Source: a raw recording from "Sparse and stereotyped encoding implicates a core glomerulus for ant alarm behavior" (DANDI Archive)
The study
The authors image odour-evoked calcium in the antennal lobe, the brain's first smell centre, of living clonal raider ants (Ooceraea biroi), using alarm pheromones, general odorants and a paraffin oil control. They ask how alarm pheromones are represented across glomeruli and how alike this is between individuals.

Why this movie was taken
It is one of many recordings across ants and odours, not chosen for what it shows. A worker 91-98 days into adulthood receives the alarm pheromone 4-methyl-3-hexanol (3%) from 2.3 to 7.3 s. GCaMP6s is in olfactory sensory neurons, whose axons end in the glomeruli; brighter means higher calcium. Right antennal lobe; up is lateral, right is anterior, though the picture may be rotated or mirrored. Left panel: fluorescence, dim planes brightened, fixed contrast. Right panel: rise over the first two volumes (largest dF/F among planes), black 0% or less to white +180%; falls are not shown, and tissue movement or depth drift can cause speckle, patches or bright edges. Maximum projection of 8 of 33 planes, 15 µm apart, 35-140 µm deep, so depth is lost; sideways movement corrected per plane. 40 volumes, about 1.2 s apart, 0-47.18 s; 0.385 µm per pixel.

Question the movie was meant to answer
Does fluorescence in the antennal lobe change around the odour, and if so where, when and for how long?

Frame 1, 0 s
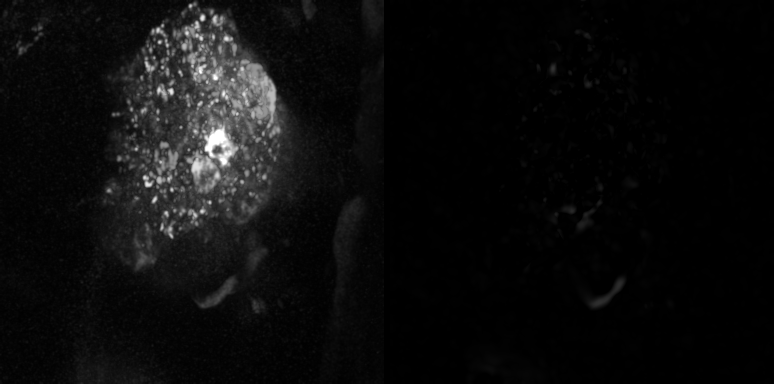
The antennal lobe is at rest, before 4-methyl-3-hexanol arrives. Olfactory sensory neurons in the antenna send their axons here and end in glomeruli, compact knots of neuropil where they synapse onto projection neurons and local interneurons. In insects, neurons sharing a receptor generally converge on one glomerulus, so an odour becomes a spatial pattern of active glomeruli; ants have hundreds. When an odorant opens the receptor channels, spikes reach the axon terminals, voltage-gated calcium channels open, and GCaMP6s brightens as calcium drives transmitter release. The experiment asks whether this alarm pheromone engages few glomeruli or many.

GCaMP6s already outlines the lobe, with a rounded glomerulus-like mass at one margin and a very bright one near the centre beside a dimmer neighbour. That brightness could reflect dense axons, strong expression or high resting calcium, so it does not by itself mean activity. The many small puncta may be axon swellings, or autofluorescent granules in this old worker.

The rise map is almost black, with faint flecks and a weak curved streak outside the main glomerular mass, probably slight tissue movement. Since this volume is half of its own baseline, that darkness is partly built in: it sets the reference, but cannot exclude spontaneous firing.

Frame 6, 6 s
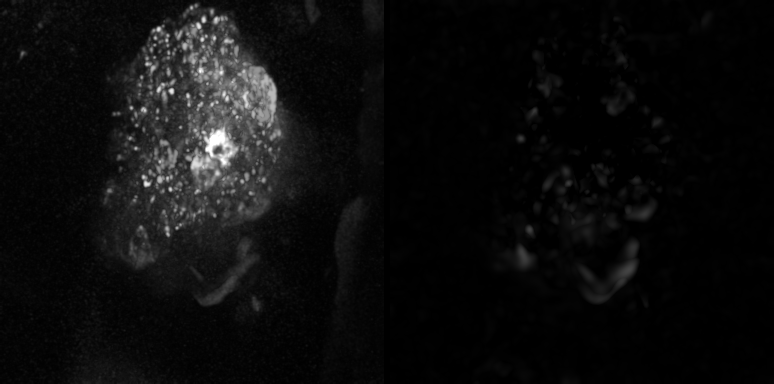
The odour has nominally been on for nearly four seconds, yet no glomerulus shows a clear calcium response. GCaMP6s usually rises within about a second of strong firing, so either the pheromone has not yet reached the antenna in quantity or the sensory neurons are being recruited slowly. A delivery lag is the likelier cause: in other trials, including a fourfold stronger dose in this ant, the clear rise also begins only around 6 to 7 s, and this lab's related protocol describes a 3 s delay in odour delivery (PMC11265976). The map stays almost dark through the first volumes after nominal onset, then shows weak, scattered patches and crescents at 5 and 6 s that change place between volumes.

Tissue movement probably explains most of them. The strand outside the lobe changes shape and brightens before the odour starts, as does a crescent at the lobe's margin that returns at 6 s. By 6 s, the dim neighbour of the brightest glomerulus looks reduced and a glomerulus-like mass at the lobe's edge looks more ring-like, suggesting a depth shift, perhaps from muscle or gut activity. A faint patch beside the large marginal glomerulus could be real terminal calcium, but must persist to count.

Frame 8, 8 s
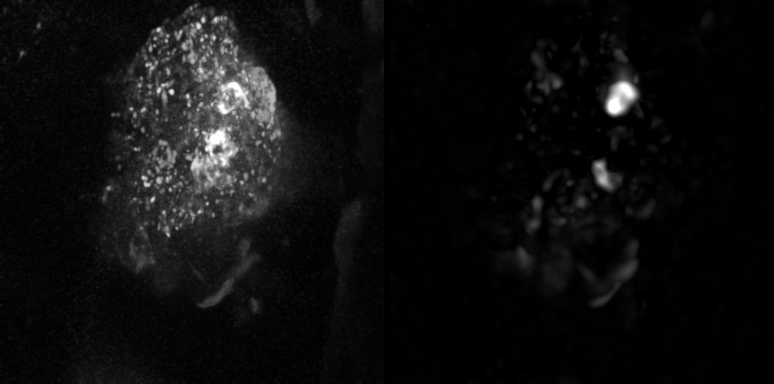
Sensory axons in one glomerulus next to the large marginal one now carry a strong calcium rise, and those in the dim neighbour of the brightest glomerulus, about 33 µm away, carry a smaller one. The first patch is the faint one seen at 6 s, so that is now better read as the start of a response. Both appear together at 7 s and strengthen in place at 8 s, when the first already reaches the top of the scale in part and the second peaks near +130%, while the stray crescents and outer strand stay weak. A common onset fits one odour stimulus reaching two sets of sensory neurons, and both sites respond with the same timing in other trials of this pheromone in this ant, so the weaker patch is probably a real response rather than movement. The rest of the lobe shows no comparable rise, so the visible response is sparse.

In fluorescence, the first glomerulus emerges as a bright arc, and its rise is stronger around a weaker middle. Sensory terminals may concentrate in its outer shell, as in many insect glomeruli, though two adjoining glomeruli could look similar.

The late onset probably reflects slow odour delivery, which would also explain why the rise continues just past nominal odour offset, with GCaMP6s lag adding to it.

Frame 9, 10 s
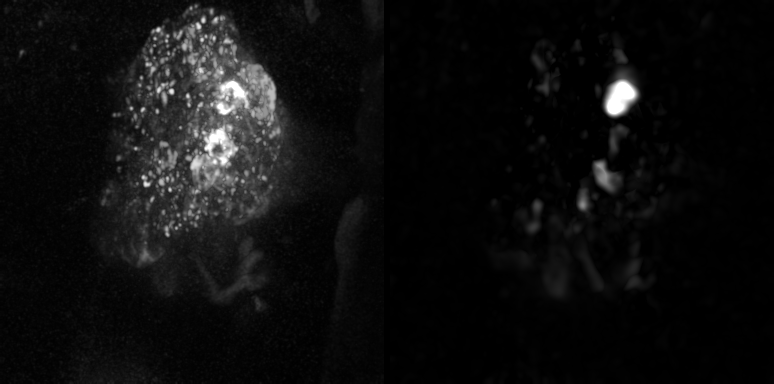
Calcium in the sensory terminals of the strongly responding glomerulus is still climbing, though the odour nominally ended more than two seconds ago. Its arc brightens further in fluorescence, and its rise now reaches the top of the map's scale almost throughout, so the true peak is hidden. GCaMP6s lag alone probably cannot explain so long a climb; odour reaching the antenna later than its nominal time, lingering there, or continued receptor firing is more likely, with slow calcium clearance helping. The weaker middle has filled in but a notch remains, so one glomerulus with a terminal-rich shell and two adjoining ones both stay possible.

The dim neighbour of the brightest glomerulus keeps its rise but has stopped growing, and looks slightly weaker. It rose above its own pre-odour fluorescence in step with the stronger site, which fits a smaller response in a second glomerulus. Because the brightest glomerulus now looks more ring-like and the outer strand has changed shape, tissue movement may alter the patch's size. A small new patch nearby is too weak to judge. Calcium has not spread across the lobe; the response stays at these few places.

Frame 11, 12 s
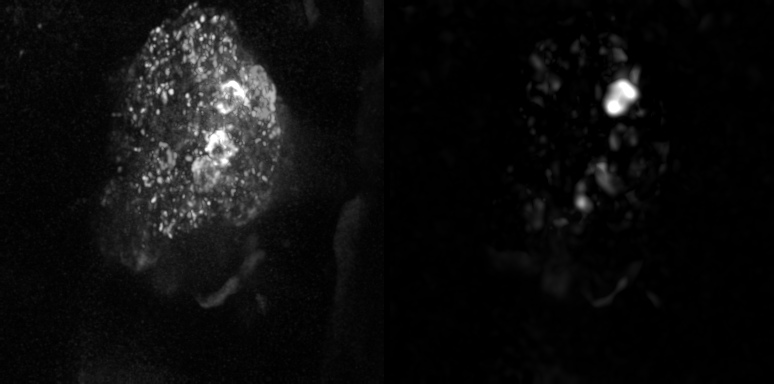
Calcium in the responding glomerulus's sensory terminals holds a plateau to 11 s and has begun to fall by 12 s, nearly five seconds after nominal odour offset. Its middle drops back below the top of the scale while its two ends stay saturated, and its arc dims slightly in fluorescence. Falling receptor drive probably now lets pumps and exchangers clear calcium faster than it enters. GCaMP6s unbinds calcium slowly, so the fall in firing likely began earlier. The middle was slower to saturate and first to drop, which fits a smaller rise there rather than a separate time course; shell and two-glomerulus readings both remain open.

The second glomerulus, the dim neighbour of the brightest one, fades over the same volumes. The small patch beside it becomes more compact and brighter instead, peaking near 11 s. A weak, slightly later rise appears at this place in other trials from the same ant, so a delayed response in further terminals is probable, although the outer strand has again changed shape and movement could contribute.

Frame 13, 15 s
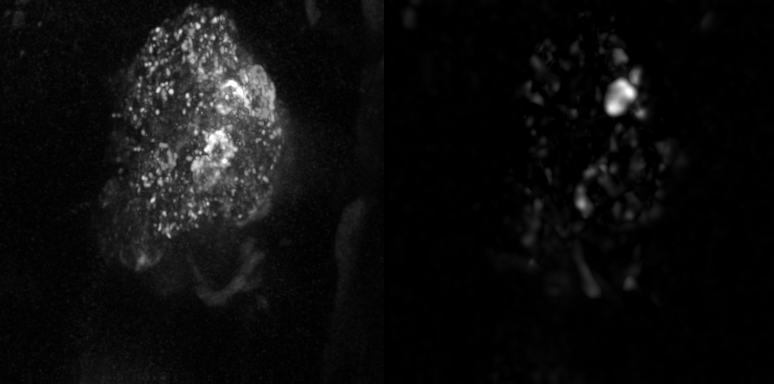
Calcium in the responding glomerulus's sensory terminals steps down by 13 s and then holds through 15 s. The two ends lose nearly all their saturation, yet the whole glomerulus is still far above baseline more than seven seconds after nominal odour offset. That is probably longer than GCaMP6s unbinding alone would hold the signal, so some receptor firing, from odour lingering at the antenna, or slow calcium clearance probably continues. The middle drops most at 13 s and then recovers slightly while the ends hold, which does not separate one glomerulus from two.

The second glomerulus, beside the brightest one, has fallen to well under half of its 8 s rise but remains above baseline, so both responding sites carry a tail. The small patch beside it stretches into a curved strip while keeping most of its strength, as a weak, later response would, but its new shape also shows displacement. The outer strand is changing to a forked shape and flecks are spreading across the lobe, so movement probably explains the new spot beside the strongly responding glomerulus.

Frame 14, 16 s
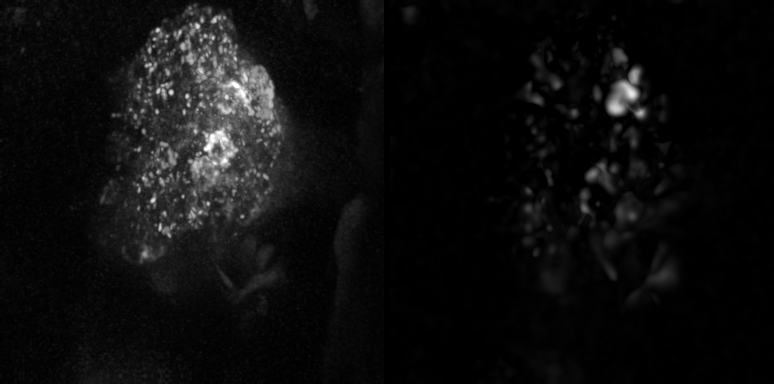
Calcium in the responding glomerulus's sensory terminals falls another step but stays far above baseline more than eight seconds after nominal odour offset. The last near-saturated spots are gone, and the arc is less bright in fluorescence. The notch has reopened between the two ends, giving a kidney shape. The middle may simply have had the smaller rise, through fewer terminals, but a depth shift could also deepen the notch.

A depth shift is clearly under way: the outer strand is now an open fork, the lower lobe edge has lost much of its outline, and new diffuse patches appear below the brightest glomerulus. The curved strip there dims along its lower part, while its upper part, which joins the second responding glomerulus, brightens along with that glomerulus. A real recovery of calcium in one site while the other falls is less likely than a change in how much of each lies in the imaged planes. The small spots flanking the strongly responding glomerulus hold or brighten as it falls. They are probably shifted edges too, though weak late activity in neighbouring terminals cannot be excluded.

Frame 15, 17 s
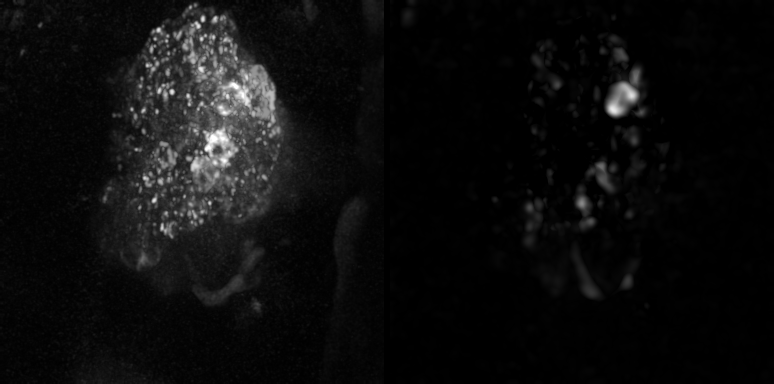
Calcium in the responding glomerulus's sensory terminals stays high almost ten seconds after nominal odour offset, with no clear further fall. Its lower end is even slightly brighter than at 16 s, but renewed firing is unlikely because the tissue has moved at the same time: the outer strand has closed from a fork into a curved band, the lower lobe edge has regained its outline, and flecks across the lobe have thinned. The 16 s drop was therefore probably partly a depth shift rather than all calcium clearance.

The notch has partly closed, leaving a rim around a weaker middle; since its shape changes with tissue position, this does not decide between one glomerulus and two adjoining ones. The flanking spots dim as the tissue shifts, supporting the edge explanation over late activity in neighbouring terminals. The second responding glomerulus, beside the brightest one, keeps about half of its 8 s rise, while the weak strip next to it breaks into separate spots. The two glomeruli presumably receive different receptor classes, so their shared tail probably points to lingering odour or slow clearance rather than a property of one receptor.

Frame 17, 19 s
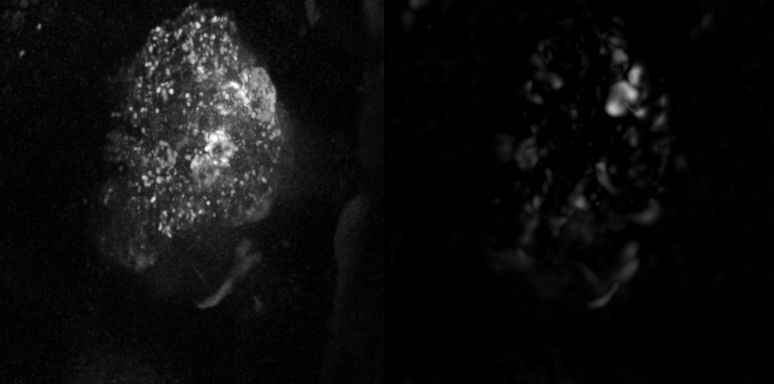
Calcium in the responding glomerulus's sensory terminals is still well above baseline about twelve seconds after nominal odour offset. It barely changes at 18 s and then dims at 19 s, but the tissue shifts at the same moment, so this step cannot be read as calcium clearance alone. Slow clearance or residual receptor firing probably still sustains the signal, and the second glomerulus beside the brightest one dims in the same volume.

On the opposite side of the lobe, a ring-like patch the size of a glomerulus and a fainter neighbour light up together within this one volume. Their fluorescence climbs while the tissue around them does not brighten, so spontaneous calcium entry in two adjoining glomeruli is a serious possibility. They start nearly seventeen seconds after nominal odour onset and nothing comparable appears there in other trials of this pheromone in this ant, so a direct odour response is unlikely; a local depth shift remains possible.

The outer strand and lower lobe edge return to a position they held near 8 s rather than to that of 16 s. The upper flanking spot brightens as the strongly responding glomerulus dims, as it did at 16 s, which supports the edge explanation for the flanking spots without ruling out weak neighbouring activity. Muscle or gut activity may drive these shifts.

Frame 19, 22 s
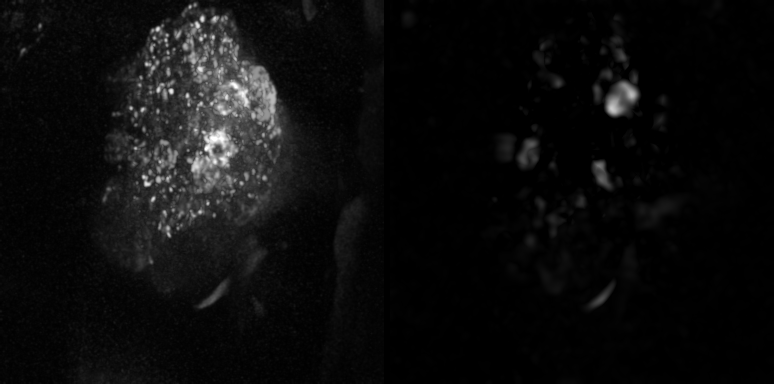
Calcium in the responding glomerulus's sensory terminals remains well above baseline nearly fifteen seconds after nominal odour offset, with no clear decline in its rise since 19 s. Its arc does look softer and more ring-like in fluorescence, so slow clearance may be hidden by a changing focal depth. The notch fills to give a rounded outline with two strong opposite sides and a weaker middle, while the upper flanking spot nearly disappears. That again links the spot to tissue position rather than to its own activity.

The second responding glomerulus, beside the brightest one, also stays above baseline and shows as a compact patch in the place where it first rose at 7 s. It is brighter than at 19 s, which tissue position probably explains better than renewed firing in one glomerulus alone.

The ring-like patch and its fainter neighbour on the opposite side of the lobe strengthen by 21 s and hold. They keep their place while the outer strand shrinks to one streak, so a sustained spontaneous calcium rise in those terminals fits better than the back-and-forth movement, though a slow depth change is not excluded.

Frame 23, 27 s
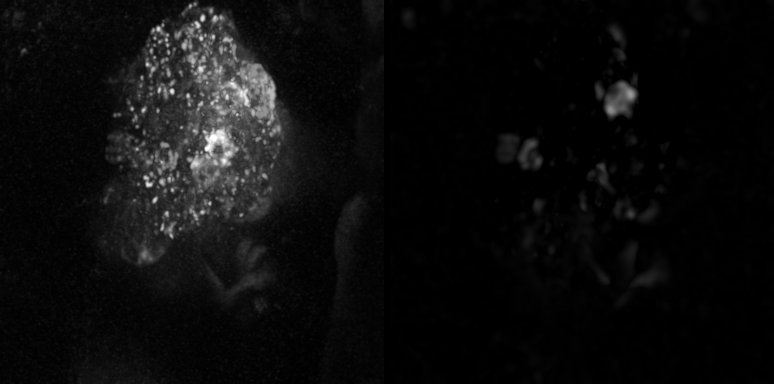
Calcium in the responding glomerulus's sensory terminals declines only gradually and is still clearly above baseline about nineteen seconds after nominal odour offset. Its two strong sides dim over successive volumes from 25 s, and the arc softens in fluorescence by 27 s. A tail this long probably needs residual receptor firing or slow calcium clearance, although the last step coincides with tissue movement and may overstate the loss.

The outer strand switches between a single streak and a bent band from one volume to the next, then forks at 27 s, so the tissue is moving back and forth, perhaps with muscle or gut activity. The second responding glomerulus, beside the brightest one, dims at 23 s, recovers by 25 s and breaks up at 27 s. Those swings probably come from movement through the imaged planes, on top of a slow decay like that of the stronger site.

The ring-like patch on the opposite side and its fainter neighbour hold nearly constant throughout, whatever the strand does. Sustained spontaneous calcium in their terminals is therefore likelier than this movement, with a lasting local depth shift as the alternative.

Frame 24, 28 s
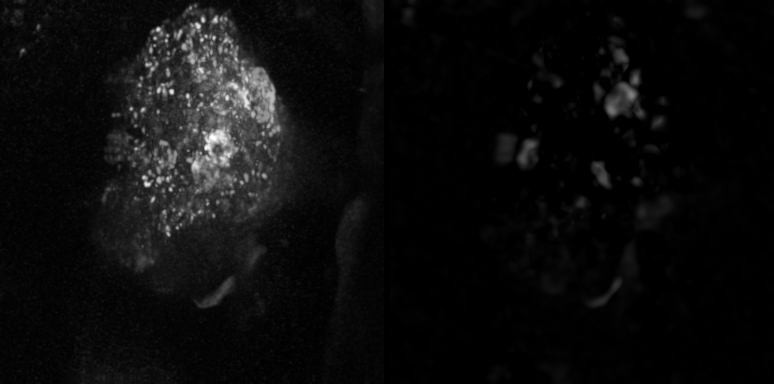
Calcium in the responding glomerulus's sensory terminals appears lower again but is still above baseline almost twenty-one seconds after nominal odour offset. A tissue shift makes the size of this step unreliable: its two strong ends dim while small spots brighten around much of its border, the lower lobe edge loses its outline, and the outer strand changes from a fork to a curved band. Several glomeruli joining in at once this late is unlikely, since the spots appear within one volume, alongside the movement, and resemble displaced edges.

The second responding glomerulus, broken up at 27 s, is a compact patch again, so its terminals still hold raised calcium and the 27 s loss was mostly displacement. On the opposite side of the lobe, the ring-like patch and its fainter neighbour keep their strength through this large shift, with only a change of outline. That favours a lasting calcium rise in their terminals, unrelated in timing to the odour, over the back-and-forth movement, though slow depth drift stays open.

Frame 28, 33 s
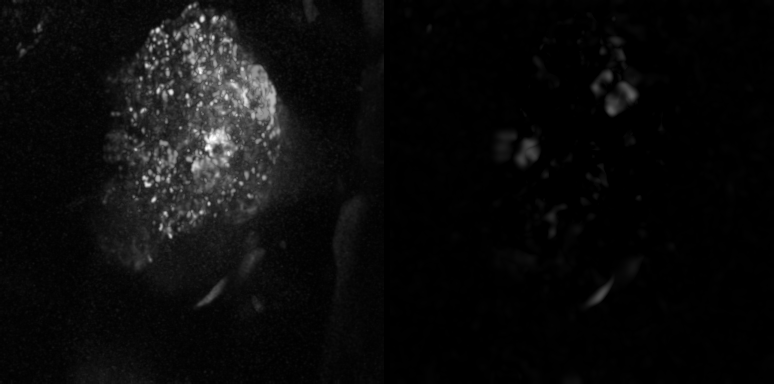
Calcium in the responding glomerulus's sensory terminals is still above baseline about twenty-five seconds after nominal odour offset, but the tail is weakening. Its brightest end recovers at 29 s, so the 28 s drop was partly tissue movement, and the whole site then falls by 33 s to roughly half of its 28 s level. Taking the movement together, the fall since 12 s follows a time constant of about 13 s, which fits lingering odour or calcium clearance outlasting most receptor firing. The last step comes with another shift: the outer strand opens into a fork from 29 to 31 s and then becomes a single streak.

The notch reopens at 30 s, separating the two ends, while a flanking spot becomes a curved patch that lasts through 33 s. Late activity in a neighbouring glomerulus is possible, but a displaced edge is likelier.

The second responding glomerulus stays raised through 31 s and then almost vanishes at 33 s. So abrupt a loss probably combines the end of its decay with the shift. Across the lobe, the ring-like patch and its neighbour persist at little-changed strength.

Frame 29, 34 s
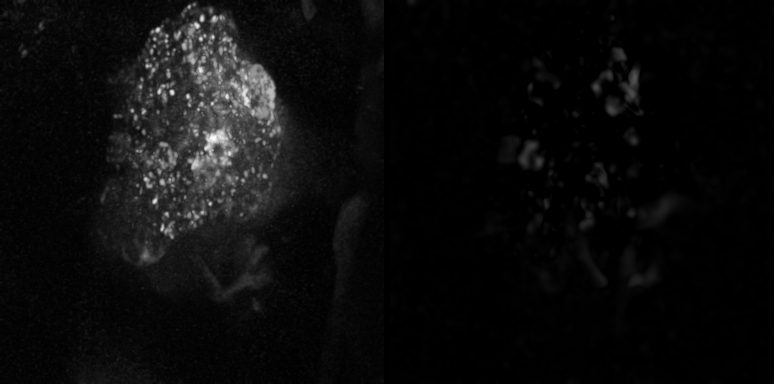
Calcium in the responding glomerulus's sensory terminals can still be detected nearly twenty-seven seconds after nominal odour offset, but this volume says little about how fast it is clearing. One end stays in place and dims, while the other breaks into narrow streaks running along the side next to the large marginal glomerulus. Terminals could not rearrange within about a second, so the tissue has probably moved through the imaged planes, and some of the apparent loss may reverse, as it partly did after 28 s. The second responding glomerulus regains only a trace of its signal.

The rest of the scene fits such a shift: the outer strand opens from a single streak into a fork, the tip of the lower lobe gains a rim, and faint patches appear both inside the lobe and beyond its margin. The curved flanking patch dims and narrows, which favours a displaced edge over late activity in a neighbouring glomerulus. Across the lobe, the ring-like patch opens into a hook and its neighbour fades. Both begin to dim here after about fourteen seconds of steady signal, as the end of a spontaneous calcium rise would, but the simultaneous shift prevents a firm reading.

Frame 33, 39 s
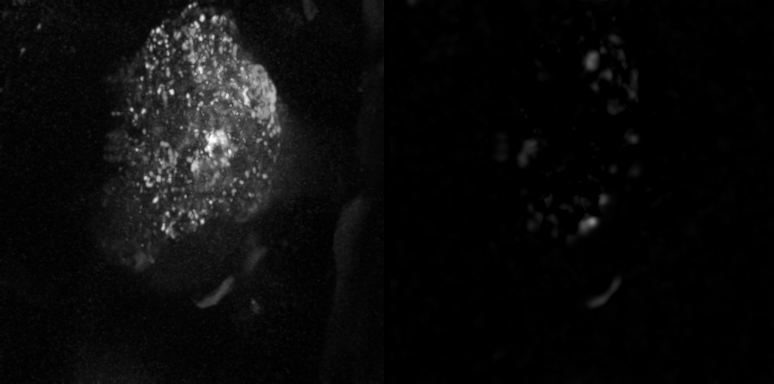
Calcium in the responding glomerulus's sensory terminals is now close to the level of the movement-related patches, about thirty-one seconds after nominal odour offset. The intact end dims from 34 to 39 s and the streaks beside the large marginal glomerulus fade, partly recover at 36 s and break up. The losses at 34 s have therefore not clearly reversed, which fits calcium clearance nearing completion, though tissue position still affects the remnant. The second responding glomerulus falls to baseline over the same seconds, so both sites finish their decay together. Across the lobe, the ring-like patch and its neighbour fade to about half.

A compact patch just beyond the strongly responding glomerulus appears within one volume at 36 s and holds its place through 39 s. The tissue around it looks unchanged from the volume before, and it survives the strand's change to a single streak, so spontaneous or late firing in a neighbouring glomerulus is the likelier reading. Nearly the same place lights up late, near 23 s, in a stronger-dose trial from this ant. A depth shift could still have exposed it.

The bright patch at the lobe's lower edge appears only at 39 s, as the strand changes and the lower outline fades, so movement is likelier than a new response.

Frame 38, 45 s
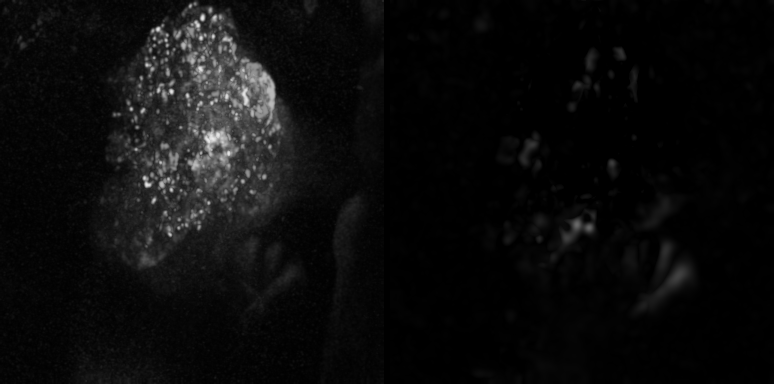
The sensory terminals that responded to the alarm pheromone have nearly returned to baseline almost thirty-eight seconds after nominal odour offset, in both responding glomeruli. At the stronger site only thin streaks beside the large marginal glomerulus remain. They brighten a little at 40 s and weaken by 45 s, no more than tissue movement could cause, so receptor drive has probably ended and calcium clearance is close to complete.

The compact patch just beyond this glomerulus holds its place through 44 s while the outer strand repeatedly changes shape, then dims and stretches at 45 s during a larger shift. Its persistence supports late or spontaneous firing of neighbouring terminals; the sudden dimming may be displacement rather than the end of that firing.

The bright lower-edge patch of 39 s vanishes within one volume, supporting movement. The strand takes almost the same forked shape at 41 and 44 s, so the tissue seems to revisit positions, perhaps through muscle or gut activity. At 45 s the strand splays and new patches surround dark puncta in the lower lobe, probably displacement too. Across the lobe, the ring-like patch persists weakly without an odour-linked time course.

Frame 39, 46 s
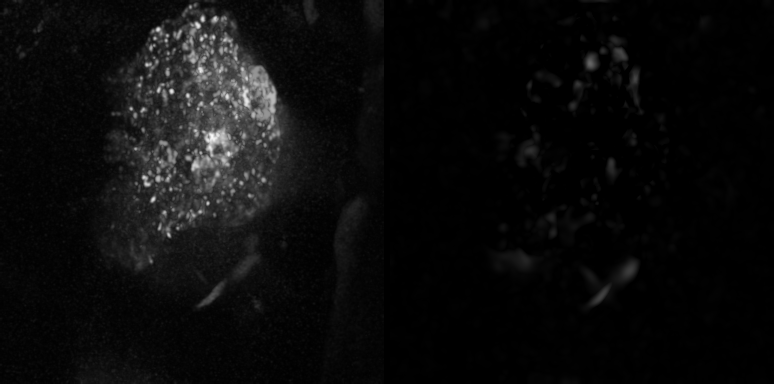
The sensory terminals that carried the odour response stay close to baseline nearly thirty-nine seconds after nominal odour offset. The streaks beside the large marginal glomerulus brighten a little, but that glomerulus itself looks narrower in fluorescence in the same volume, so tissue movement explains this better than renewed receptor firing.

The compact patch just beyond the responding glomerulus becomes round and brighter again, so its 45 s dimming was a passing shift; late or spontaneous firing there remains likely but unproven. The patches around dark puncta in the lower lobe mostly vanish within this volume, supporting displacement, while the outer strand becomes a crossed band and the lower lobe outline fades.

Across the recording, the alarm pheromone gives a sparse response: one strong site, and a second, weaker glomerulus beside the brightest one that rises with it. Calcium is clear in both by 7–8 s; the weaker site peaks near 8 s and the strong one around 10–11 s, and both then decay over about twenty-five to thirty seconds. A third, weaker and slightly later rise beside the second glomerulus is probable. Other weak patches cannot be separated from movement or spontaneous activity.

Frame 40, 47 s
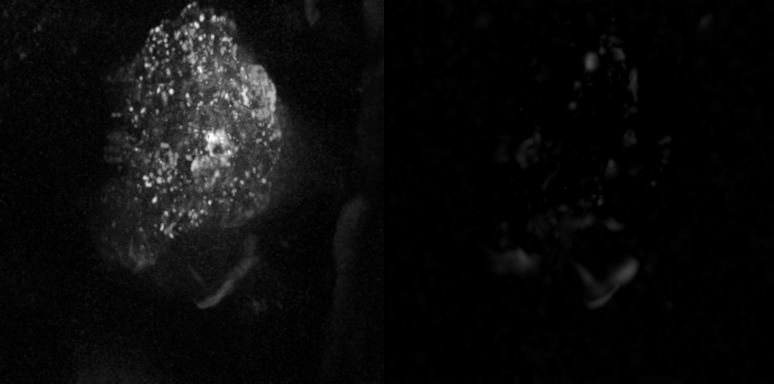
The sensory terminals that responded to the alarm pheromone end the recording close to baseline, almost forty seconds after nominal odour offset. The streak beside the large marginal glomerulus dims again, so its brightening at 46 s was no renewed firing. The compact patch just beyond the responding glomerulus nearly keeps its shape and brightness as the outer strand changes from a crossed band to a V, so this shift does not explain it. Late or spontaneous firing there is likely, but its start, nearly thirty seconds after odour offset, gives no direct link to the pheromone. Patches near the lower lobe edge strengthen as that edge regains its outline, which fits displacement.

Because the map saturated around 10 s, the size of the maximum stays unknown; fluorescence places it at about 10 to 11 s. The lobe as a whole has dimmed by roughly a tenth, so the map may slightly understate the last of the tail. This trial, with movement and without the paraffin oil control in view, supports a sparse response at two sites, one strong and one weak, but cannot exclude weaker glomeruli.

